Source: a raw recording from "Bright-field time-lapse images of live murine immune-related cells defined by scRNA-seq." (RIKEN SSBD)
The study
The depositors filmed single live mouse cells, then isolated each with an automated cell picker and profiled it by single-cell RNA sequencing, which gave its type. One set covers three cell lines (T cell, leukemia, hematopoietic progenitor); the other covers primary blood CD4+ T, CD8+ T and B cells.

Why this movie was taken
It is one of many single-cell recordings that pair label-free images with a sequencing-defined type; it was not chosen for a particular event. This cell was typed as the leukemia line; the lines were apparently imaged as a mixture (inferred from the file name). Greyscale bright field, Nikon Ti2-E inverted microscope, 20x objective, one focal plane; brightness is optical contrast and depends on focus, not a reporter. 30 frames, 1 min apart, 0 to 29 min. The field is a 32 x 32 µm crop, enlarged 4x (0.08 µm per pixel as shown), with fixed contrast and no frame averaging. The crop appears re-centred on the cell, so travel cannot be measured. Any other cell in view is of unknown type. No treatment or stimulus is recorded; medium, temperature and substrate are unknown.

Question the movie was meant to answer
What do the shape, outline and internal texture of this cell look like over 29 min, and do they change?

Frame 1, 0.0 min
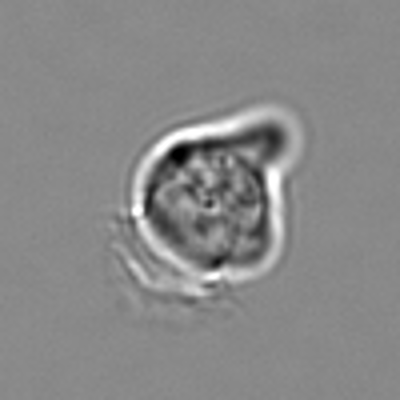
The system is a single mouse leukemia cell, a blood-lineage cell that normally grows in suspension or only loosely attached. In such cells a large nucleus fills much of the body, with organelles packed into the remaining cytoplasm. Under the membrane, an actin-myosin cortex sets the shape: contraction rounds the cell and can drive out blebs where the cortex weakens or detaches, while branched actin polymerization pushes out thin sheets. With no label or recorded stimulus, the recording probes how far this machinery reshapes a cell at rest over half an hour, before sequencing assigns its type.

At the start the cell is intact and already asymmetric. Its body, about 11 µm across, has a sharp continuous edge and a finely mottled interior, with no clear nuclear boundary or condensed chromosomes. A blunt, smooth lobe of roughly 3 µm protrudes from one shoulder and lacks the granular texture of the body, so it is probably organelle-poor cytoplasm: a bleb, a pseudopod or a uropod-like tail. On roughly the opposite side, faint curved ridges lie outside the main edge, suggesting a thin ruffled lamella on the substrate. The pairing hints at front-rear polarity, but one frame cannot show which end leads, or whether either structure is growing.

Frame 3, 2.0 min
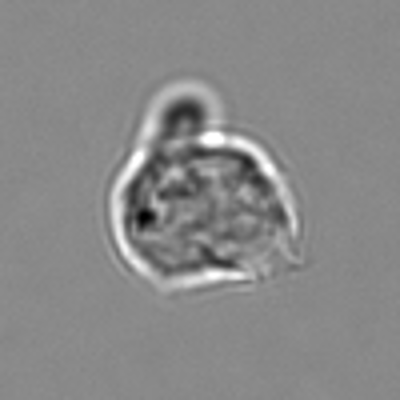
The cell is polarised and reshaping as it turns: its thick lobe and thin sheet both shift around the body in the same sense, but by unequal amounts. In two minutes the lobe moves by about 50° and the sheet by roughly twice that, so they stay on broadly opposite sides without facing each other squarely. This is more than a rigid turn; the thin edge is also being re-sited. The lobe is probably a uropod-like tail, since an ordinary bleb expands for 10-30 s and retracts over 1-2 min in other cells (PMC4632591), and the thin side is probably the front. Without a travel record, that assignment stays open, and one-minute sampling cannot exclude one lobe retracting as another forms.

The thin side remodels fastest. Its broad ruffles give way by 1 min to a narrow, spike-like fold, then by 2 min to a thin sheet between two pointed margins, where the body's thick edge fades. Actin assembly and membrane folding probably drive this. The body also bulges broadly on one flank at 1 min, then becomes more dome-shaped, suggesting shifting cortical tension. A dark granule, if it is the same one throughout, shifts in the same sense as the lobe, as bulk turning combined with cytoplasmic flow would produce.

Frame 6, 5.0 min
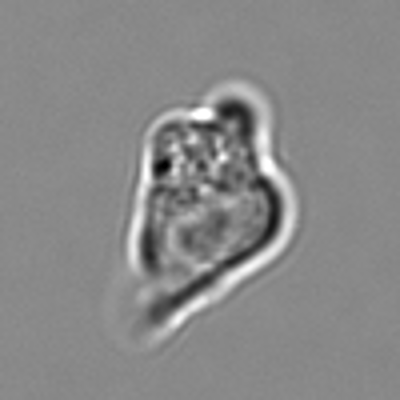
The cell is rebuilding its thin end while keeping its thick lobe, and its contents have sorted toward the lobe. At 3 min the lobe lengthens and narrows while the body spreads into a granule-bearing bulge, a squared, smoother shoulder, and a thin sheet drawn out to a tapering process. By 4 min bulge and shoulder have been pulled into one elongated oval; the process has gone, its end of the body is smooth and rounded, and small ruffles appear on the flank. By 5 min a thick, straight oblique edge runs to a pointed tip on the ruffled side, with a faint, broad lamella beside it. Probably actin assembly collapsed at one site and restarted at another, so the front is being re-sited more than the whole cell is turning.

The lobe bends at 4 min and by 5 min is a short stump beside a squared, vesicle-packed shoulder. Five minutes of persistence favours a uropod-like tail over a simple bleb.

A smoother oval region, probably the nucleus, becomes distinct from 4 min, although focus may contribute. Vesicles and the dark granule crowd on the lobe side of it. Migrating leukocytes usually carry the nucleus forward, followed by the centrosome and organelles (PMC12307229), which supports the front-rear reading, as does the body's stretching. Actual migration remains unproven.

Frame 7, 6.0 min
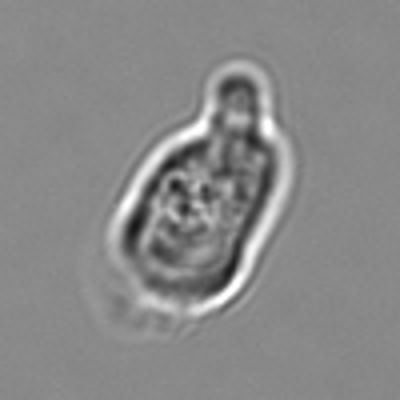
The cell is streamlining along its axis: the squared shoulder beside the lobe has become a smooth taper, and the lobe now stands as a straight knob on a distinct neck. Actomyosin contraction around the rear probably squeezed the shoulder inward and pushed cytoplasm into the knob and forward. The knob now shows some internal texture, as a uropod carrying organelles would, and its persistence to 6 min weighs further against a simple bleb.

At the opposite end, the long oblique fold and pointed tip have gone. The body ends in a rounded edge, with a faint, finely ruffled lamella beyond it, so the re-sited front has persisted for a second minute while its thick fold was absorbed or flattened.

Inside, the vesicles and dark granules now cluster mid-body and the nuclear region is hard to delimit, so the tidy front-to-back sorting I described at 5 min was transient or partly a matter of focus. Flow, cell rolling or vesicles overlying the nucleus could each explain this.

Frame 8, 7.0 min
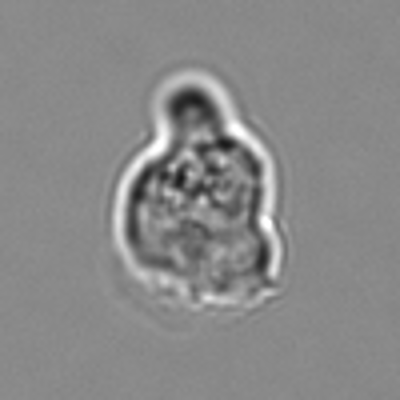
The cell is opening a broad, ruffling front while its rear knob settles back into the body. The smooth, thick edge that capped the front at 6 min has broken into a ragged, folded margin reaching right across that end, probably because renewed actin assembly is lifting and folding membrane there. The faint lamella still lies beyond part of it, so this front has held for a third minute and widened rather than moved elsewhere.

A new notch on one flank separates the body from a bulge behind the ruffles. Local cortical contraction could pinch it in, or the front may simply have spread wider than the body behind it.

The knob's neck has become a wide taper, suggesting the squeeze at its base has relaxed. Vesicles and dark granules again crowd toward the knob, leaving smoother material ahead, so the sorting fluctuates rather than being lost. Whether that smooth zone is nucleus or cytoplasm is unclear, and rolling or focus could contribute.

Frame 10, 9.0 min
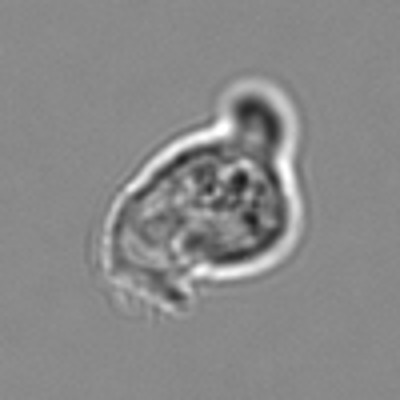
The cell is turning its axis by concentrating its front on one side. At 8 min the wide front flattened into a faint lamella with small ruffles at one corner. By 9 min that broad lamella was gone and a smooth but thin, weakly contrasted edge closed most of that end, while a narrow, folded lip with fine spikes remained on the ruffled side. Branched actin assembly probably won locally there while the remaining sheet was withdrawn. The thin edge suggests that this end stayed flat, rather than rounding up under renewed cortical tension as the thicker-edged rest of the body has. The flank notch from 7 min disappeared, and a new one now undercuts the lip.

The knob shifted in the same sense, by roughly a third of a right angle, so front and rear stay coupled. Its neck is defined again, and its soft halo, broader than the body's, suggests it sits at another height, as a raised uropod would. Granules stay at its base, weakening my claim that it carries organelles.

A smooth, rimmed oval about 5 µm long appeared near the front at 8 min, then became indistinct. Nucleus, large vacuole and focus all remain possible explanations.

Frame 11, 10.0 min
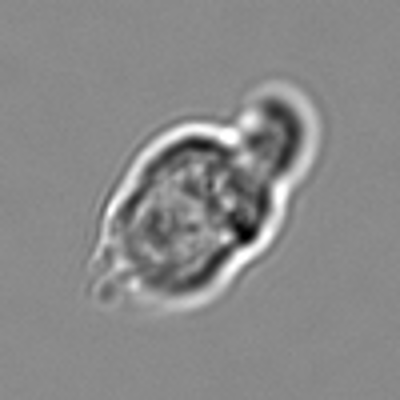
The cell is squeezing its rear and pushing cytoplasm into the knob while its front dwindles. The knob is longer and fuller, with a deep cleft on one side of its neck and mottled texture plus a dark spot inside. This partly restores the idea that it carries organelles, which I doubted at 9 min. A shallow second indentation now marks the flank farther forward, with a very dark granule or granule cluster against it. Actomyosin contraction behind the main body probably produces this shape, although a membrane fold or rolling could add to the dark spot.

At the front, the folded lip has shrunk to a few short, finger-like projections around a small loop. The notch beneath it has filled into a smooth, rounded flank, so net actin-driven protrusion has probably fallen there while pressure rounds the body out. Projections and knob shifted around the body in the same sense and remain roughly opposite, supporting one shared polarity axis, though whole-cell rotation would look similar.

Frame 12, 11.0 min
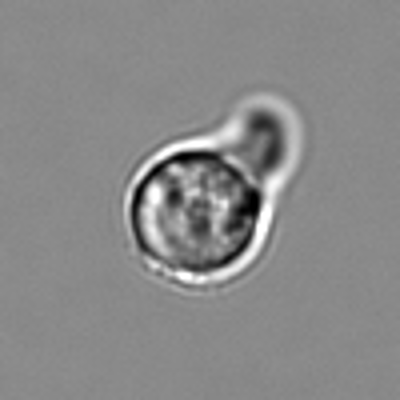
The cell has pulled in its front and rounded up while keeping its knob. Within a minute the elongated body became an almost perfect sphere-like disc about 10.5 µm across. The finger-like projections shrank to a thin crumpled rim on the side opposite the knob. Cortical actomyosin tension probably rose around the whole body as protrusion failed. Loss of adhesion at the front would give the same recoil, with the smaller outline implying a taller cell, if volume held. Mitotic rounding usually takes longer, and no condensed chromosomes are visible.

A thin, continuous edge now crosses the knob's base, so the body's cortex may close off the neck, as in a bleb pushed out past its cortex. Alternatively, the softly focused knob simply overlaps the body at another height. The knob has also lost its mottling and dark spot, which again weakens my claim that it carries organelles. The darkest granules remain in the body beside its base, so some front-rear asymmetry survives the rounding.

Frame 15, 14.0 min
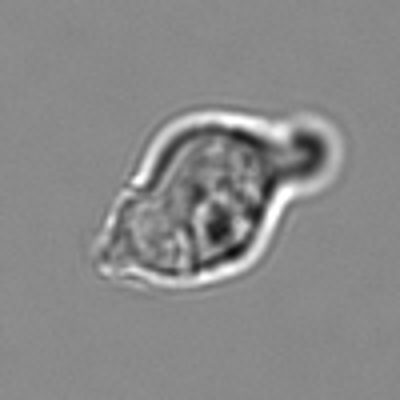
The cell has ended its rounded phase and rebuilt a front on the side away from the knob, so polarity memory outlasted the loss of protrusion. At 12 min the body is still compact, and along part of its outline the edge contrast reverses while the knob's does not. The body has therefore probably changed height, as a cell that lost its grip and rounded up would. A faint, feathery veil already reappears beside it. By 13 min the end farther round from the veil has become a tapered, ragged margin of short folds, and by 14 min a broad lobe with a pointed corner has filled, stretching the body from about 10.5 to roughly 16 µm. Actin assembly probably led, with cytoplasm following as cortical tension relaxed. This quick reversal argues against mitotic rounding.

Between 13 and 14 min, front and knob shift around the body in the same sense, as in earlier turns. The knob is now shorter and its neck opens continuously into the body, so the edge across its base at 11 min was probably overlap or a transient closure.

A flank notch and an internal curved line now set off the finely textured front lobe from the darker granules behind, suggesting a cortical constriction or membrane fold; nuclear position remains unclear.

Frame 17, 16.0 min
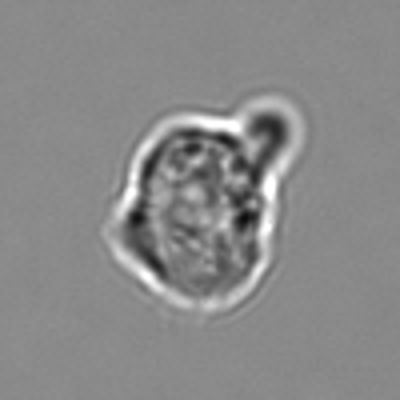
The cell withdraws its new front, then re-extends it on a turned axis. By 15 min the lobe has been drawn in, shortening the body from about 16 to 11-12 µm and leaving a cluster of spiky folds. Membrane probably crumpled there as the sheet lost adhesion or cortical tension rose, a milder version of the 11 min rounding. By 16 min a broad, smoother-edged end has refilled beside that site, stretching the body to about 14 µm. The old ruffled side survives only as a pointed corner, perhaps a residual attachment.

From 15 to 16 min the knob shifts around the body in the same sense, by roughly 20°, but the front moves about three times as far. Front re-siting therefore probably adds to any whole-cell turning. The knob now bends against the body, keeping its connection along one side.

The notch and internal line from 14 min vanished within a minute, favouring a transient fold or constriction. Dark granules lie mostly toward the rear and knob-side flank, with finer texture ahead; the nucleus remains unresolved.

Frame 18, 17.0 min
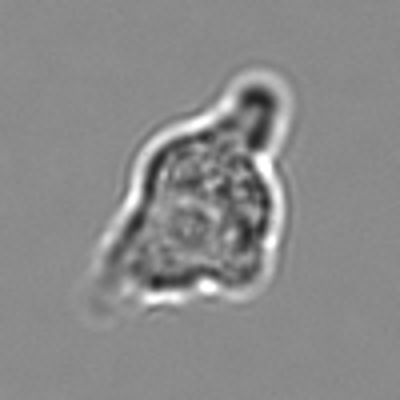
The cell splits its broad front and lets one corner win, stretching along a line from that corner to the knob. The smooth end that refilled at 16 min has been drawn in and indented, leaving a short rounded corner on one side. From the other, the pointed corner has grown into a faint, tapering extension roughly 4-5 µm beyond the body. Actin assembly has probably concentrated there while cortical contraction pulled in the rest of the edge. My "residual attachment" reading of that corner now looks incomplete, since it is at least partly protrusive, though a membrane tether drawn out by retraction remains possible.

At the rear, the bent knob has straightened, and the shoulder beside it now slopes into a wide neck, with body texture reaching its base. Tension along the lengthening axis, or cytoplasm moving rearward, could do this. The very dark flank granule, if the same one, stays near its place, so whole-cell turning probably explains little of the front's switch. A faint oval of about 3 µm appears mid-body, rather small for the nucleus.

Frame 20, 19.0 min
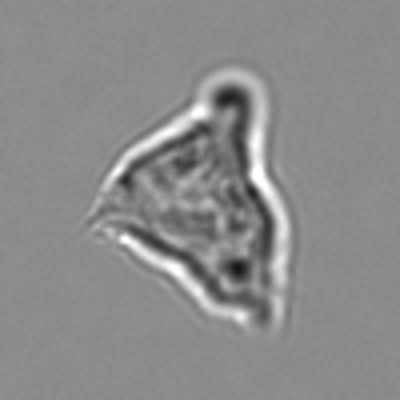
The cell abandons its single front, then protrudes at two competing corners. By 18 min the tapering extension was gone and the body had closed into a rounded shape about 12 µm wide with a flattened base. My claim at 17 min that one corner had won was premature. Cortical contraction or lost adhesion probably pulled it in, as at 11 min.

Within the next minute the body becomes triangular. One corner carries a thin, folded lip with fine spikes, probably actin-driven, about 100° round from the knob; the other is a thicker, tapering arm farther away, about 140° from the knob. The nearly straight edge between them suggests cortical tension strung between two protruding or adhering points. The very dark granule, if the same one, now lies inside the arm, so cytoplasm has probably flowed into it.

The knob persists throughout, now merging into a long, wide neck on a stretched flank. It shifts little while the corners change greatly, so the rear remains more stable than the front.

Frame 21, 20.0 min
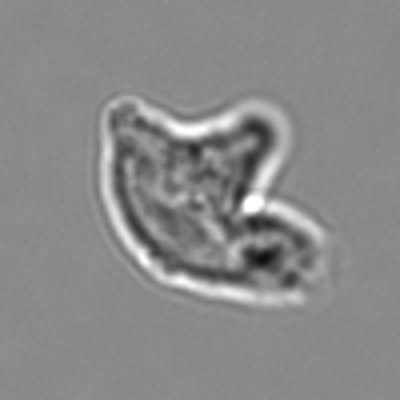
The cell resolves its two-corner contest in favour of the arm, folding as it does so. The thick arm has swollen into a lobe roughly 7 µm wide with a ragged, faint-edged end, where actin assembly is probably advancing. A cluster of very dark granules now fills its centre, supporting cytoplasmic flow into it. The other corner has lost its spiky lip and become a blunt, rounded corner, while the taut edge between them has bulged into a smooth curve, as if tension there relaxed.

A deep cleft, about 4 µm, now cuts the flank between lobe and knob. The two have swung toward each other, which whole-cell turning cannot explain; local cortical contraction or bending at a hinge probably does. The very bright point in the cleft is probably light focused by its curved edges.

The knob has shortened into a wide corner, partly absorbed into the body, and no longer sits opposite the front. Front and rear are therefore less rigidly coupled than I suggested earlier.

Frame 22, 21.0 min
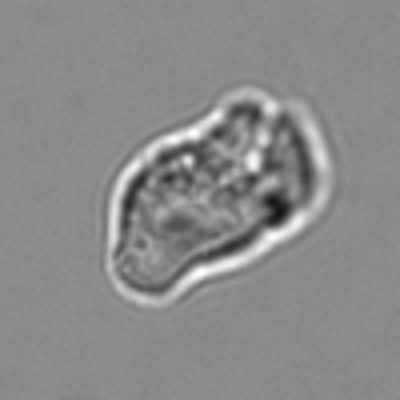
The cell closes its hinge: the granule-filled lobe has swung up against the remnant of the knob, and the open cleft between them has narrowed to a slit about 4-5 µm deep. Contraction along the cleft probably drew the two together, although the lobe could partly overlap the body at another height. The lobe's ragged margin is now a smooth, thick-edged crescent, so protrusion there has probably stalled, and my reading at 20 min that the arm had won was premature. Its very dark granules, if the same ones, now sit at the crescent's base against the flank.

At the far end, a blunt, finely textured lobe has formed, probably from the other corner as cytoplasm filled it. All these features have shifted around the body in one sense but by unequal amounts, suggesting turning combined with deformation. Coarse granules gather on the knob side, with smoother material toward the blunt lobe. That could foreshadow reversed polarity, but its edge shows no ruffles, so pressure-driven filling is equally possible.

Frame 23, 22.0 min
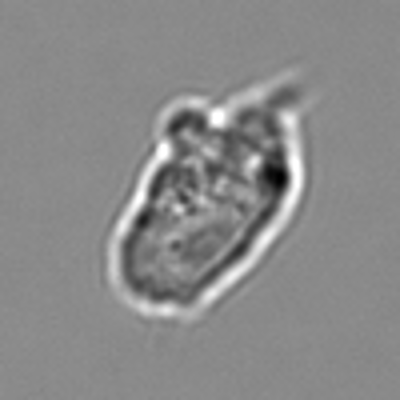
The cell reopens its hinge and sends out a thin process from the folded side. The slit beside the knob has shortened to a notch, so the cleft walls probably relaxed apart or the lobe slid out from overlap. The lobe's smooth crescent has given way to a faint, tapering extension, reaching about 3-4 µm beyond the body between two fine edges. Renewed actin assembly could drive it, making the stall I inferred at 21 min only a pause; a membrane tail pulled from a lingering attachment would look similar.

At the opposite end, the blunt lobe has broadened and its concave flank has straightened, consistent with cytoplasm filling it. Coarse granules remain toward the knob and extension, finer texture toward the blunt end. That keeps reversed polarity possible, with the extension as a tail, but the blunt edge still shows no clear ruffles.

Knob and very dark granules shift around the body in the same sense, so turning probably contributes too.

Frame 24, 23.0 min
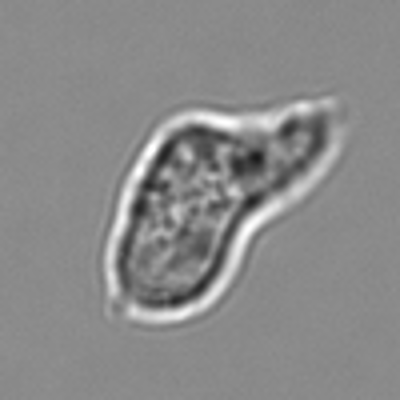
The cell absorbs its knob and fills the thin process into a thick arm. The knob's two flanking notches are gone and a smooth, rounded shoulder stands in their place, so cortical tension has probably pushed its contents back into the body. This is the clearest loss so far of a rear marker that had outlasted several fronts, though one-minute sampling cannot fully exclude the knob swinging into the arm.

The arm is now roughly 5 µm wide, with textured contents and a faint-edged tip. This filling fits cytoplasm flowing into an actin-driven protrusion and weakens the simple membrane-tail reading from 22 min. The very dark granules, if the same ones, now lie in its neck, where the formerly convex flank has become concave as the body narrowed.

The opposite end remains smooth and finely textured, with only a tiny tag at one corner: a small protrusion or retraction remnant. Which end leads remains undecided: the arm could be a front or a new uropod.

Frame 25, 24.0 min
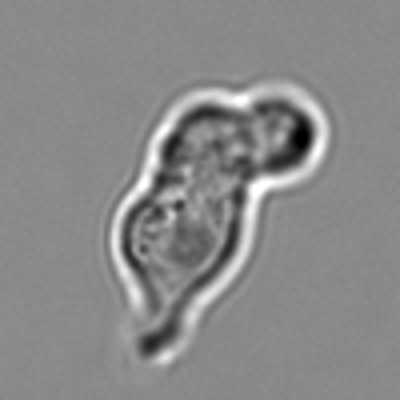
The cell pinches its arm into a rounded knob and draws its blunt end into a narrow stalk. The arm's faint, ragged tip has become a smooth, thick-edged head about 5-6 µm wide, so protrusion there has probably stopped and pressure has rounded it out. Its soft focus suggests it is raised, like a uropod. The knob's disappearance at 23 min therefore looks less final: the rear may have been rebuilt from the arm.

A new indentation on the opposite flank also narrows the body midway, probably through cortical actomyosin contraction. Vesicles crowd beside it, while a smoother, darker oval, perhaps part of the nucleus, lies toward the stalk.

The stalk, about 2 µm wide and bent at its tip, extends from the end that carried the tiny tag. A faint veil around the tip favours an actin-driven front, but a tail stretched from an attachment would look similar. The very dark patch inside the knob may be the earlier granules carried in, or light refracted by its thick edge.

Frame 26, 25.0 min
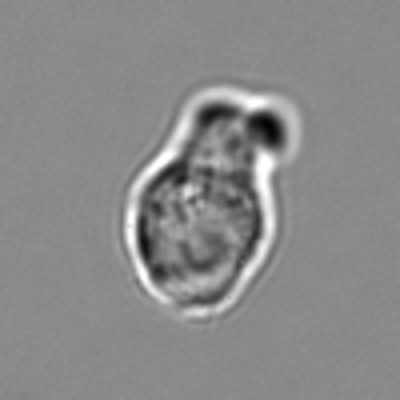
The cell recoils along its axis, drawing in the stalk and pushing its contents toward that end. The overall span falls from over 20 to roughly 16 µm, and a smooth, rounded body about 10 µm wide fills the place where the stalk tapered. The veil has gone too, so either the front's actin support collapsed or an attachment let go; contraction then probably absorbed the process.

At the opposite end, the broad rounded head has shrunk to a knob about 3 µm across, perched beside a narrowed, roughly 5 µm wide rear segment. The midbody constriction has become the shoulder between this segment and the body, as if the cortex there squeezed cytoplasm forward. The result resembles the original lobe, which supports a rebuilt uropod-like rear, though tilting could also make the head look smaller.

The knob is now almost uniformly dark and softly focused, so refraction through a raised cap seems likelier than carried granules. Vesicles lie mid-body, with a dark, curved line toward the rounded end, perhaps a nuclear edge or membrane fold.

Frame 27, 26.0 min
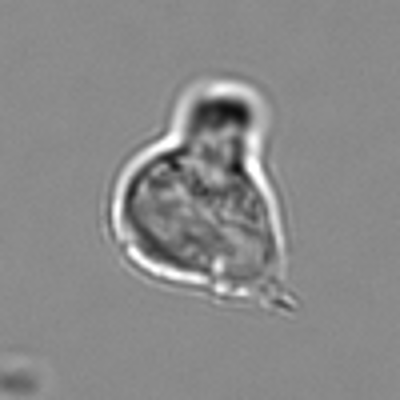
The cell restarts its front at one corner and gathers its rear into a single knob. About a minute after the stalk recoiled, a tuft of short folds and fine spikes, roughly 3 µm long, projects from the end opposite the knob, and the body edge beside it thins. Local actin assembly probably lifts membrane there, with a small infold on the adjoining margin; crumpled membrane at a lingering attachment is less likely, because that end was smooth at 25 min.

The small side knob is no longer separate from the rear segment, leaving one blunt stub about 4-5 µm wide. Cortical tension may have merged them, or the knob may have rolled over the segment. My match of that side knob to the original lobe was therefore too specific: the whole segment now acts as the uropod-like rear.

One flank runs nearly straight from neck to tuft, suggesting tension between the ends, while the other bulges. Vesicles crowd below the neck with smoother material ahead, restoring front-rear sorting; the curved line has gone, so the nucleus stays unresolved.

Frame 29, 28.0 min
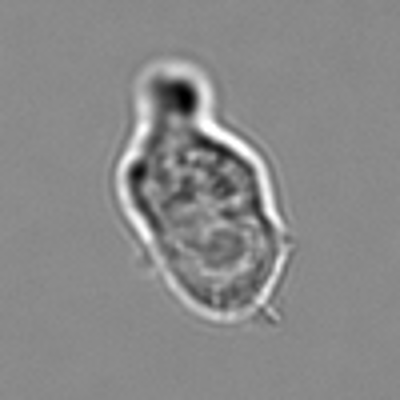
The cell lengthens along its axis, then trades a broad ruffling front for a smooth, filled one. By 27 min the tuft was gone; a pointed, creased margin had formed opposite the knob, with a faint lamella several µm long on the flank that had been bulging. Actin assembly had probably spread sideways from the 26 min site. Within another minute cytoplasm filled this end into a smooth dome, leaving only fine spikes on one side and a trace where the lamella lay. They could be filopodia or retraction fibres.

The rear stub stretched into a column about 6 µm long at 27 min, then shortened to a knob on a tapering neck as the body's squared shoulders smoothed. Contraction there probably helped drive contents forward.

Coarse vesicles stay behind the neck, while a rimmed oval of about 4-5 µm now lies near the front, resembling the one at 8 min. It may be part of the nucleus or a vacuole, though focus could exaggerate it.

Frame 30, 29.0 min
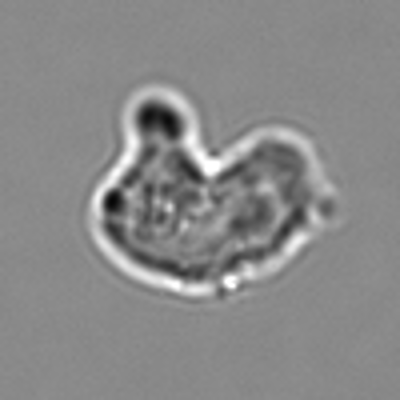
The cell bends sharply at mid-body and swings its front toward the flank that carried the fine spikes at 28 min. A V-shaped cleft about 3 µm deep now separates knob from front lobe, while the opposite flank has become a long convex curve. The knob and the very dark flank granule, if the same one, move little, so whole-cell turning explains only a small part. Local actomyosin contraction at the cleft probably folds the cell, or cytoplasm fills a newly sited protrusion, much as at 20 min.

The lobe is mostly smooth-edged, with a small soft tag at its tip and a bright fold on its outer margin. These could be renewed protrusion or remnants of the old front. Coarse vesicles stay on the knob side; the front oval has become a vaguer dark patch inside the lobe, its identity still unresolved.

The recording ends with the cell intact and still reshaping: its rear, though at times absorbed or rebuilt, has been generally steadier than its front. Migration and a fixed polarity remain unproven.

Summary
The cell behaves as a self-reshaping, actomyosin-driven body, probably with actin assembly pushing out folds and lamellae, cortical contraction drawing them in, and cytoplasm refilling whichever side yields. No treatment is recorded, and none of these molecules is labelled. From 0 to 10 min a uropod-like knob persisted while the ruffling front, mostly on the far side, was repeatedly re-sited. At 11 min the front collapsed and the body rounded to about 10.5 µm, the outlined area including the knob falling by nearly a third; at 12 min the body probably sat at a changed height, and by 14 min it had protruded again away from the knob. From 15 to 19 min fronts were withdrawn, moved and split between two corners. At 20-21 min the cell folded at a deep cleft; by 23 min the old knob was absorbed and a thin process had filled into an arm. That arm rounded into a new knob-like head at 24 min, while a stalk extended opposite and recoiled by 25 min. Ruffling resumed at 26-27 min, the front filled smoothly at 28 min, and the cell bent again at 29 min.

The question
The movie answers clearly for shape and outline, and partly for texture. Shape changes every minute: a body with one lobe (0 min), a near-disc (11 min), a stretched cell with a tapering corner (17 min), an arm-bearing cell (23 min) and a bent, cleft cell (29 min). The outline alternates between thick, smooth edges and thin, ruffled or spiky margins (6, 9, 27 min). Inside, coarse vesicles and dark granules often gather toward the knob with finer material ahead (9, 28, 29 min), but this sorting fluctuates, and focus contributes. A smooth zone with a darker core about 3 µm across recurs away from the knob (4, 8, 28 min); it could be a nucleus with its nucleolus, but is never securely resolved. Re-centring hides travel, so migration remains unproven. One cell cannot define the leukemia type: of three other recordings of this line, two showed near-circular cells that barely changed over 29 min, and one showed a cell that repeatedly rounded and ruffled without a lasting knob.

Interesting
1. The rear outlasts the front: the knob survived front collapse at 11 min, kept a broader, softer halo than the body in most frames, as a raised structure would, and was apparently rebuilt from an arm at 23-24 min. This could mean polarity memory is held at the rear. Some human chronic lymphocytic leukemia cells also polarise without added stimulus and form uropods (PMC7010256). Confidence is moderate for the persistence, low for the mechanism. Test: image labelled myosin II, ezrin and F-actin in uncropped movies, then inhibit ROCK.

2. Fronts fail and restart within one to three minutes, sometimes at competing corners (11-14, 17-20, 25-26 min). This could reflect excitable actin dynamics or weak adhesion releasing. The cycling is well supported; its cause is open. Test: film faster with an actin reporter, vary the coating, and inhibit Arp2/3; interference reflection would show adhesion.

3. The cell folds at deep flank clefts (20-21, 29 min), with granules moving into the swelling lobe at 19-20 min. Local contraction could steer cytoplasm, though overlap at another height could imitate a fold. Confidence is low to moderate. Test: 3D imaging with membrane, nuclear and lysosomal dyes, plus local myosin photoinhibition.

